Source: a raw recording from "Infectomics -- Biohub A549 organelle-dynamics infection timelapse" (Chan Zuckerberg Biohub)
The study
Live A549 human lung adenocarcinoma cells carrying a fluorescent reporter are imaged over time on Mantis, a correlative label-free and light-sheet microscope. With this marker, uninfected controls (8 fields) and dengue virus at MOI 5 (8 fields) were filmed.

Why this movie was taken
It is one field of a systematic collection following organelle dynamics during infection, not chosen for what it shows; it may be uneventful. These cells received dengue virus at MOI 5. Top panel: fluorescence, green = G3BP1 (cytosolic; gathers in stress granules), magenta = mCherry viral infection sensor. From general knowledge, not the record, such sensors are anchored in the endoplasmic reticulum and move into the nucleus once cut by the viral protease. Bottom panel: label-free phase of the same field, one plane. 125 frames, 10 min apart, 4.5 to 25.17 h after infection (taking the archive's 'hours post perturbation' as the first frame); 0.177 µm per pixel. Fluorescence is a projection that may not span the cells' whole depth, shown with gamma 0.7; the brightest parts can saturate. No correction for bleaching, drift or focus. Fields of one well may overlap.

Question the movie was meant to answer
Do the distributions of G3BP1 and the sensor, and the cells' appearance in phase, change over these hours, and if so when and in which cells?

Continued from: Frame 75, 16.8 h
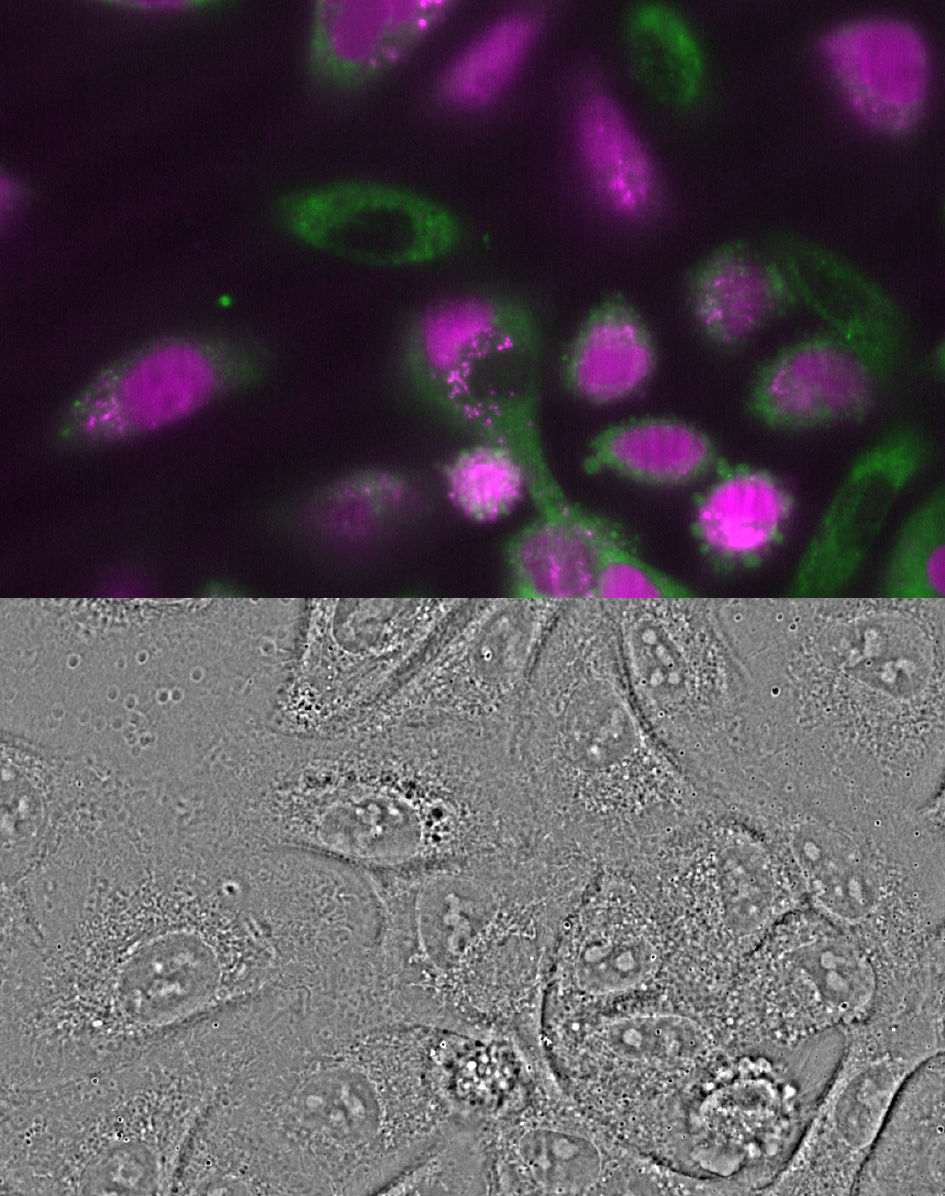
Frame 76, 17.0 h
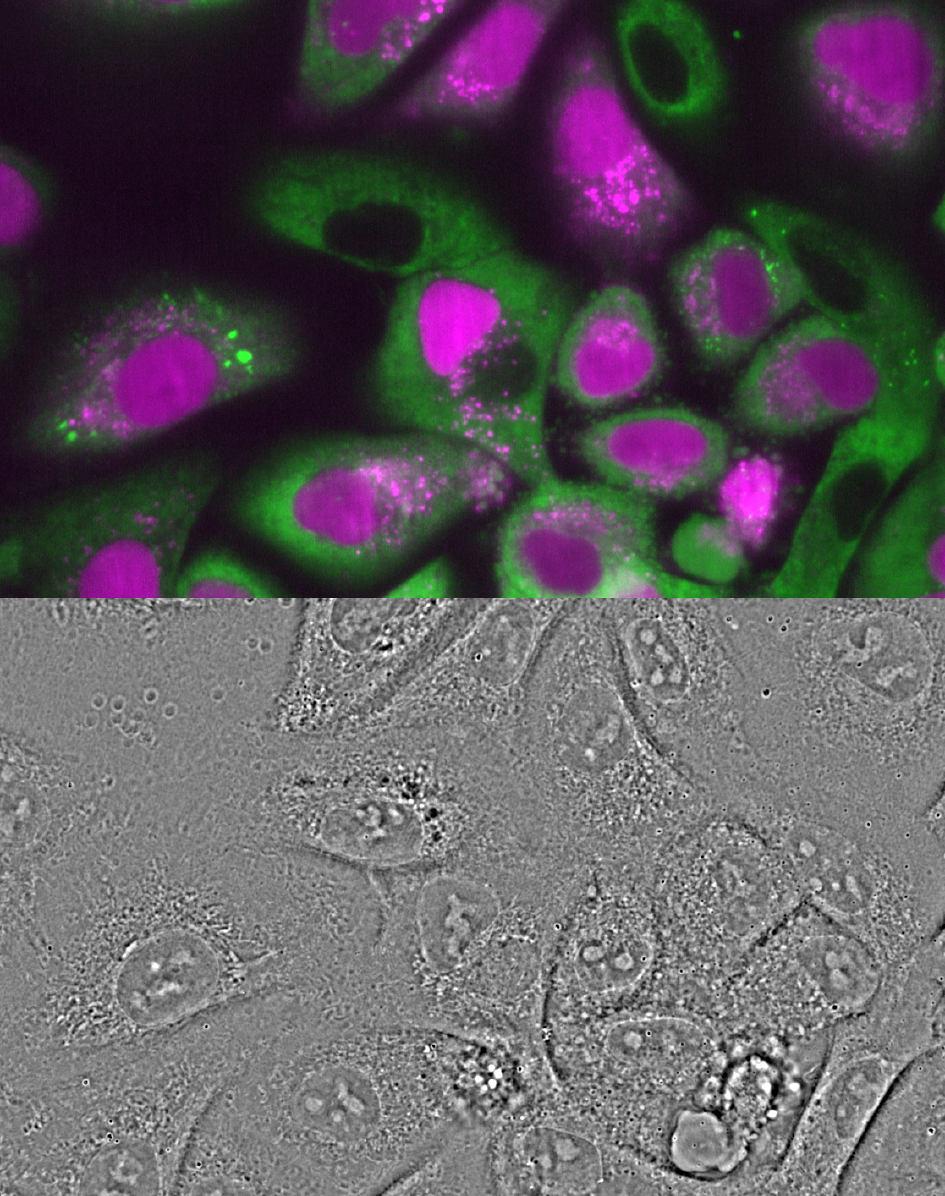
The dying compact cell progresses from widespread blebbing to collapse: by 17.0 h its sensor-rich core has shrunk to an irregular remnant, and one large, smooth blister beside it holds mostly diffuse G3BP1. Small blebs may have merged, or the membrane may have lifted from weakened cortex and filled with cytosol while sensor-bearing membranes stayed in the core. This fits late apoptosis or secondary necrosis.

With the fluorescence plane back among the flat cells, the left-hand cell's G3BP1 bodies reappear beside the nucleus, so their absence at 16.8 h was focal and they remain persistent stress granule candidates.

The central cell is now the strongest infection candidate. Its nuclear sensor, rising since about 9 h, outshines its own puncta and neighbouring nuclei, as protease-freed mCherry would. Its nucleus borders a rounded zone that holds little G3BP1 and shows no obvious nucleoli in phase. The zone was already there at 4.5 h, filled with sensor haze that drained as the nucleus brightened. It is therefore more likely a pre-existing membrane-rich region whose anchored sensor was cut than a compartment built by the infection, though its identity is unknown.

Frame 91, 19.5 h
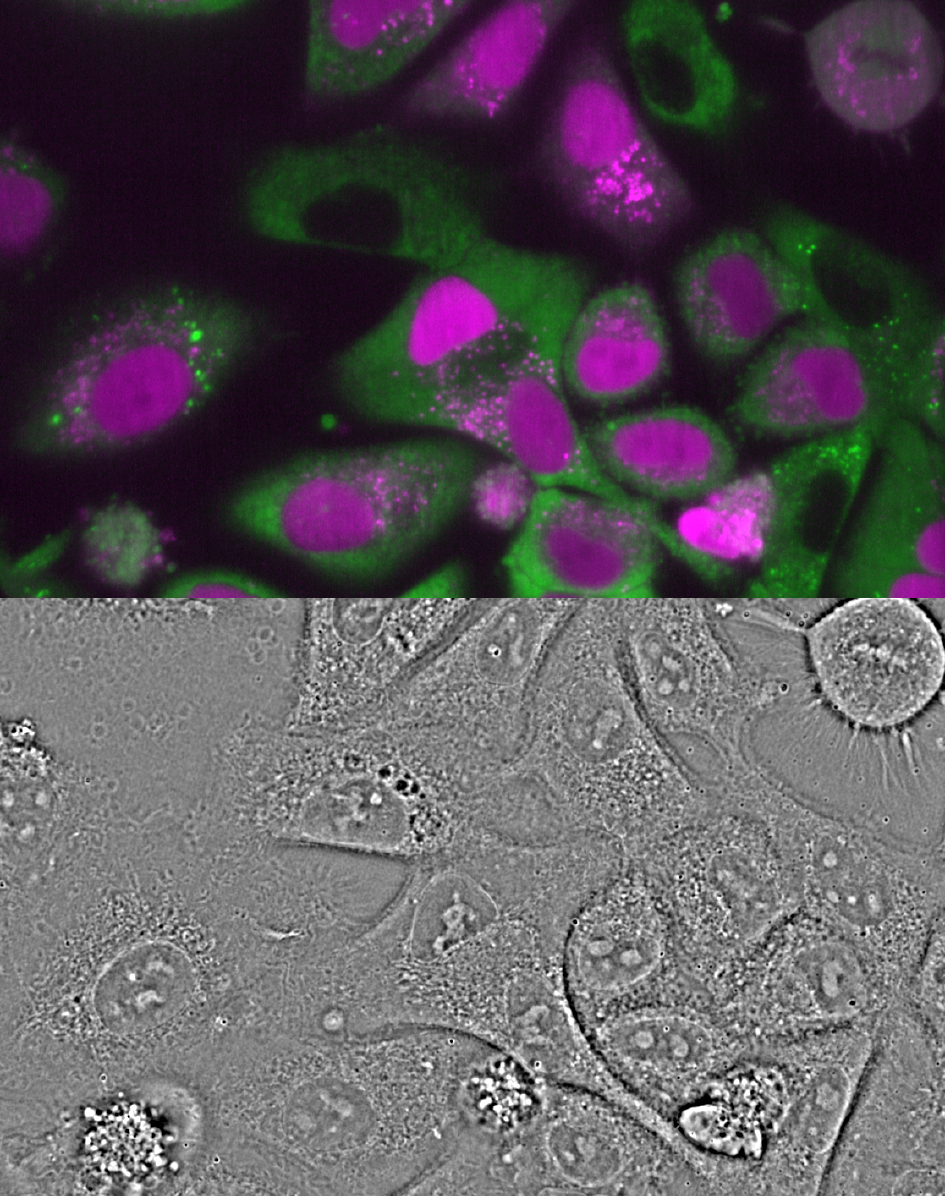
A sensor-bearing nucleus, probably of a cell crawling up from the lower edge, arrives beside the central cell. It squeezes through the gap beside the lower daughter at 18.2–18.7 h and reaches the central cell by 19.2 h, trailing a thin tail in which G3BP1 is punctate around 18 h. It holds roughly half the central nucleus's mCherry, which argues against a long-shared cytoplasm. The G3BP1-poor zone belonged to the central cell before this arrival. The central cell's bright nucleus still fits protease cleavage.

The lower-left cell, whose nucleus had long outshone its cytoplasm and whose G3BP1 granules had already dispersed, collapses between 18.0 and 18.3 h into a granular remnant, probably by apoptosis. It is the third sensor-bright cell to die. In the earlier dying cell, the blister loses G3BP1 and gains sensor by 17.5 h, suggesting failing internal barriers.

The large upper-right cell rounds by 19.2 h and shows a chromosome bar, so division continues. The left-hand cell keeps its G3BP1 foci and those in the upper sensor-bearing daughter largely fade, but sensor-lacking neighbours at the right now form puncta, one from about 17 h and a second by 19.5 h. Granules are thus spreading to cells whose infection cannot be read.

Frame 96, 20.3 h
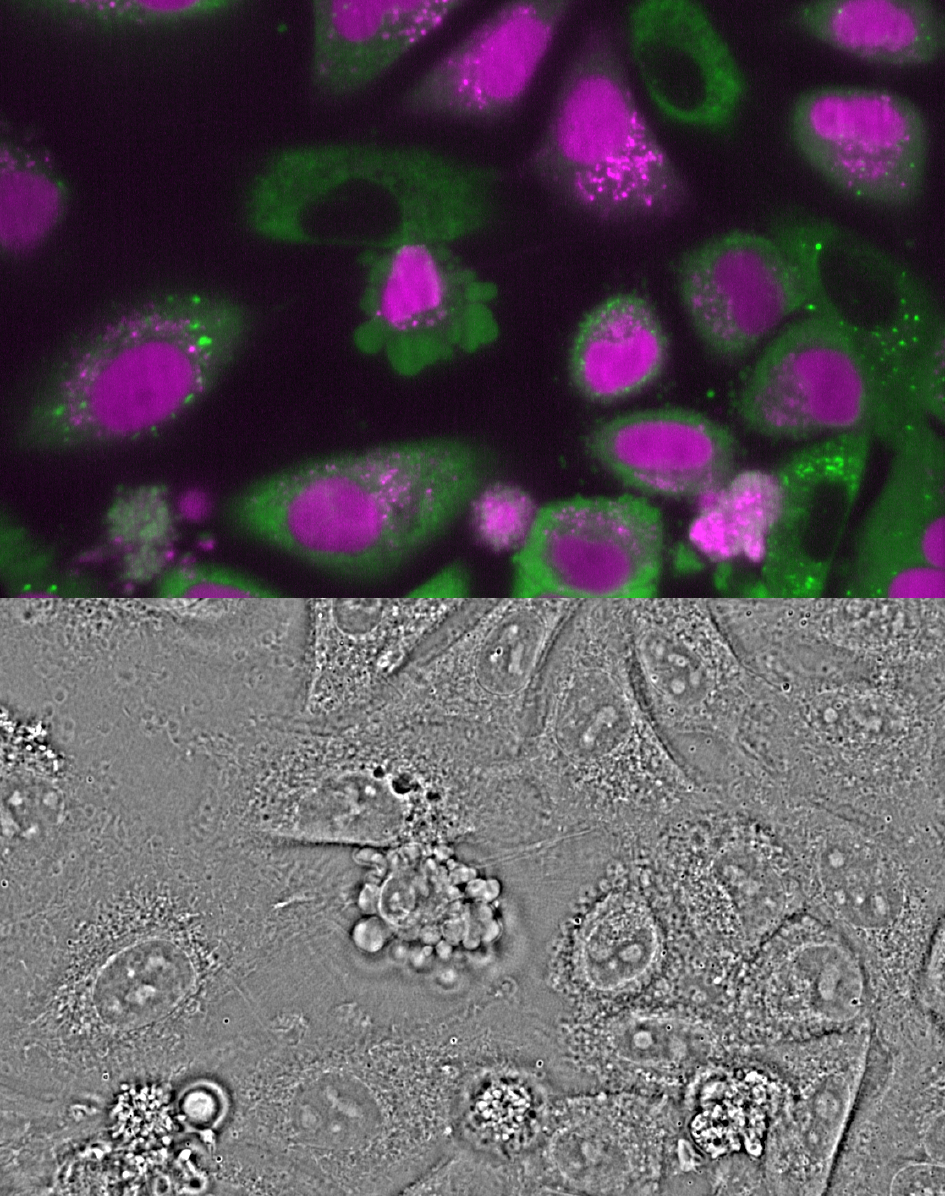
The central cell, the strongest infection candidate, now dies, probably by apoptosis. It is fully spread with a bright, smooth nucleus at 20.2 h; by 20.3 h it has torn free and contracted into a blebbing ball against the vacuolated neighbour. Its blebs hold diffuse G3BP1, while mCherry stays concentrated in a shrunken nucleus. No G3BP1 foci were visible in its body before death, so this fourth collapse of a sensor-bright cell does not require stress granules. It fits infection-linked death without proving it.

The migrant's nucleus and long tail vanish in the same ten minutes, leaving one collapsed body. The two nuclei may have come to share a fused cell, or two attached cells collapsed together.

The upper-right cell elongates at 19.7 h, blebs at 19.8 h and has two daughters with sensor-bearing nuclei by 20.0 h, so its blebbing accompanied division. The sensor-filled blister on the second compact cell's remnant shrinks away, probably ruptured. The left-hand cell keeps its G3BP1 foci, and the sensor-lacking cell beside that remnant now carries a dense cluster of bright ones, so granule formation continues in cells that cannot report protease activity.

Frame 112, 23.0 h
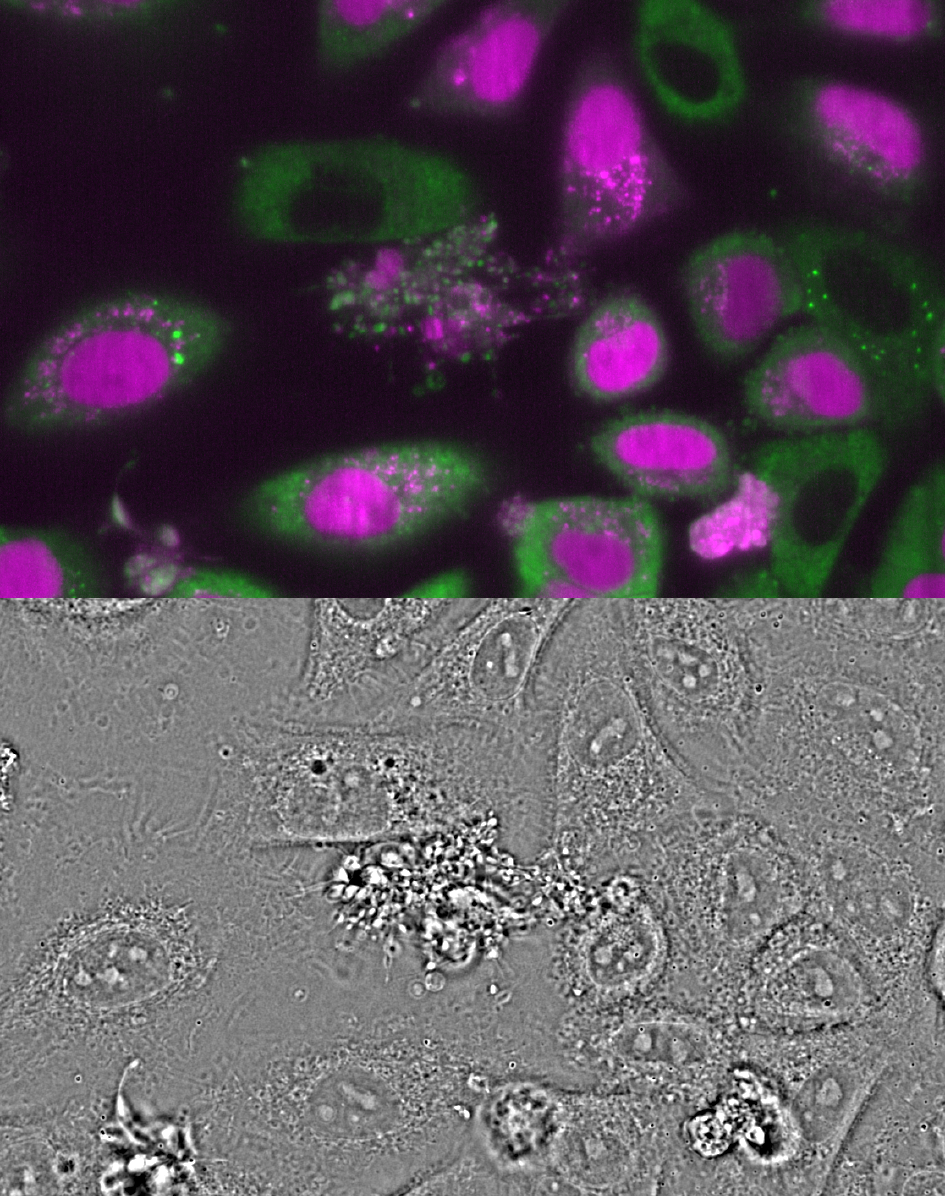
The dead central cell passes from blebbing to disintegration. By 20.8 h its mCherry no longer fills one shrunken nucleus and its G3BP1-filled blebs have pinched off as separate bodies. Most of these bodies have left view by 22.2 h, through rupture, drifting away or loss of focus. The remnant becomes granular, with G3BP1 and sensor in intermingled particles and a few sensor-rich lumps, possibly nuclear fragments. By 23.0 h it has been drawn out toward the oval daughter, perhaps by adhesion to moving neighbours; uptake is not shown.

G3BP1 puncta prove reversible in sensor-lacking cells. The dense cluster in the lower-right one is gone by 20.8 h. The vacuolated one forms puncta from 21.2 h, prominent at 21.7–22.2 h, then returns to diffuse G3BP1 by 22.5 h. Transient translation blocks could assemble and dissolve stress granules this way, though a focus shift remains possible. The left-hand cell's foci persist.

Nuclear sensor keeps climbing in survivors. In the spread cell below the dead one it rises by about 40% over 21–23 h while the cell narrows, and both oval daughters brighten as well. Protease cleavage is likely, although thickening may contribute.

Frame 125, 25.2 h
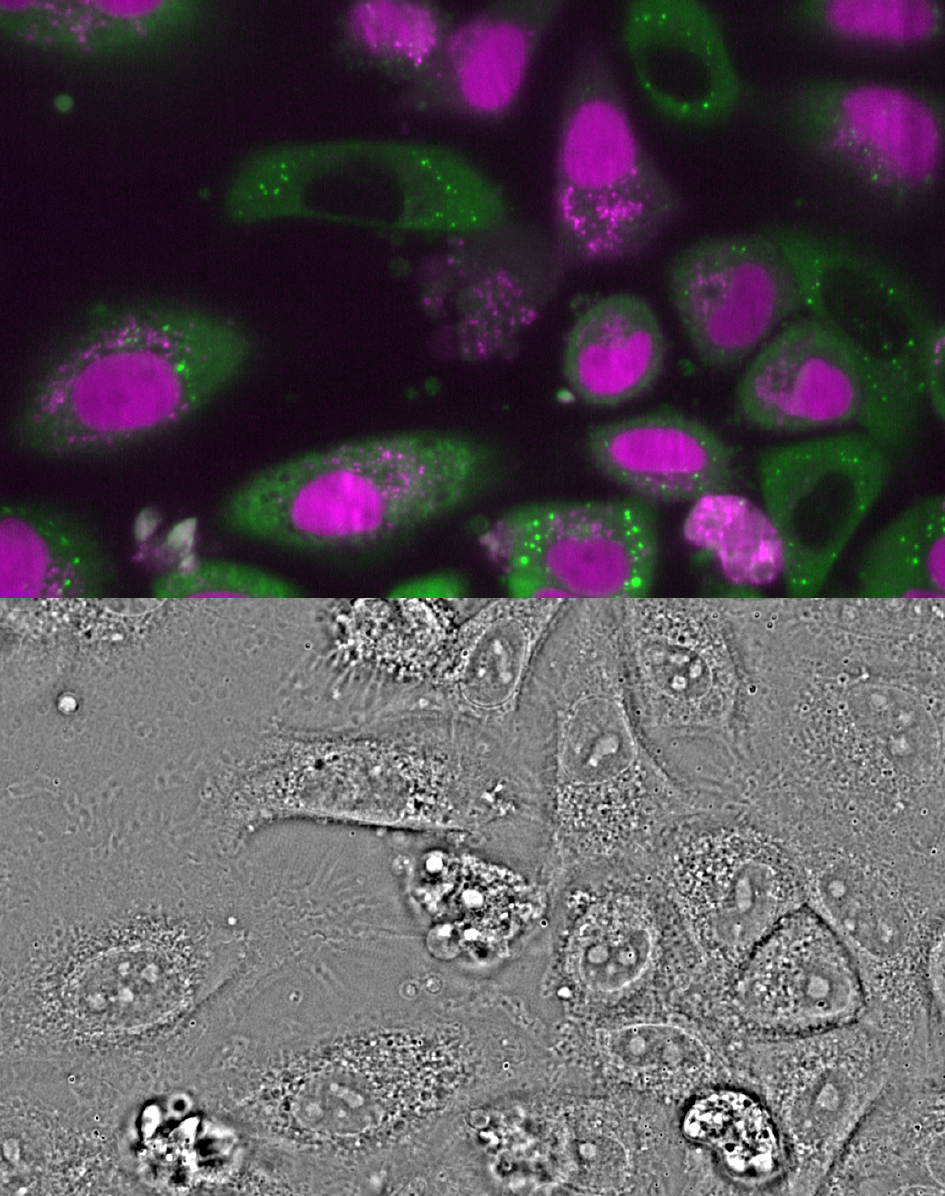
G3BP1 condensation now appears in more cells, consistent with stress granules forming as translation initiation falters. In the lower sensor-bearing cell, small puncta at 23.7 h become numerous by 24.2 h and persist as larger foci at 25.2 h. Its nuclear mCherry is about twice its 14 h level and now holds steady, so granules arrive hours after the sensor began to move. Puncta return in the vacuolated sensor-lacking cell by 24.5–24.8 h, supporting reversible assembly at 21–22 h over focus alone. Other sensor-lacking neighbours show foci too, so the trigger could be infection, signals from dying or infected cells, or culture stress; uninfected wells also hold an occasional cell with puncta. The left-hand cell's foci shrink.

The dead central cell's drawn-out remnant rounds up between 23.7 and 24.2 h. It swells a smooth, reporter-filled blister that fades by 25.2 h, probably as membranes leak in secondary necrosis; the rounding weakens the idea of ongoing neighbour pulling.

The spread cell with a bright nucleus survives. A sensor-bearing cell at the top edge, faintly punctate for G3BP1 at 24.2–24.3 h, contracts by 24.5 h into a blebbing body. No chromosome plate appears by 25.2 h, so it is probably dying, though it is cut off by the field.

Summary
G3BP1 diffuses through the cytosol and condenses with stalled mRNAs when translation initiation fails. The sensor should release mCherry to nuclei once dengue protease cuts it. At 4.5 h, G3BP1 is diffuse and sensor-bearing nuclei are only faint. Mitoses follow at 5.3–5.7, 7.3–7.5, 7.7–7.8, 13.3–13.5, about 14 and 20 h, so the culture keeps proliferating.

Nuclear mCherry starts rising at 8.5–9.8 h in the central and lower-left cells, climbs in the two compact and left-hand cells by about 12–13 h, and later in nearly every sensor-bearing cell. The compact, lower-left and central cells collapse at 14.3, 16.8, 18.3 and 20.3 h, and a top-edge cell at 24.5 h, probably by apoptosis; the older remnants blister and leak.

Lasting G3BP1 foci form in the lower-left cell at 12.7–16.5 h, the left-hand cell from 14.2 h, sensor-lacking cells at the right from about 17 h, the vacuolated cell at 21–22 h, and several cells by 24–25 h. Most cells remain attached at the end.

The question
Yes, both distributions change. Nuclear mCherry is low at 4.5 and 7.5 h, higher by 14.3 h and high in most sensor-bearing cells by 25.2 h; the central cell at 17.0 h shows it best, and its cytoplasmic haze drains as its nucleus fills. G3BP1 shifts from diffuse to punctate in the lower-left cell (13.3 h), left-hand cell (14.3, 17.0 h), sensor-lacking cells (19.5 h) and lower sensor-bearing cell (25.2 h). Phase shows division (7.5 h), blebbing death (14.3, 17.0 h) and granular remnants (25.2 h).

Protease cleavage is the best explanation of the sensor shift: sensor-bearing nuclei in uninfected wells stay near baseline for all 20 h, another infected field repeats the rise, and a similar reporter moves from about 8 h in dengue-infected but not mock cells (PMC9640912). Puncta are commoner here than in uninfected wells but not exclusive to infection. Overall G3BP1 dimming also occurs in uninfected wells, though somewhat less, so most of it need not be viral. Sensor-lacking cells cannot report infection.

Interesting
1. G3BP1 foci follow the sensor rise in some cells but not others. The lower-left and left-hand cells form them as their nuclei brighten; the central cell, the brightest, dies without visible foci. Dengue may suppress granules most where protease is most active. Confidence is moderate for the pattern, low for the cause. Staining for eIF3, NS3 and double-stranded RNA, plus cycloheximide to dissolve true stress granules, would test this.

2. All the clear deaths strike sensor-bearing cells, four of them sensor-bright, and no sensor-lacking cell visibly dies. Uninfected wells also contain blebbing deaths, so infection is not the only cause, and numbers are small. Count deaths per cell across all fields, and with a protease inhibitor.

3. A rounded zone beside the central nucleus is present from 4.5 h, holds little G3BP1, and loses its sensor haze between about 10 and 14 h as the nucleus gains mCherry. It could be a membrane-rich reservoir of uncut sensor. Its draining is fairly certain, its identity not. ER, lysosome and lamin markers would decide.

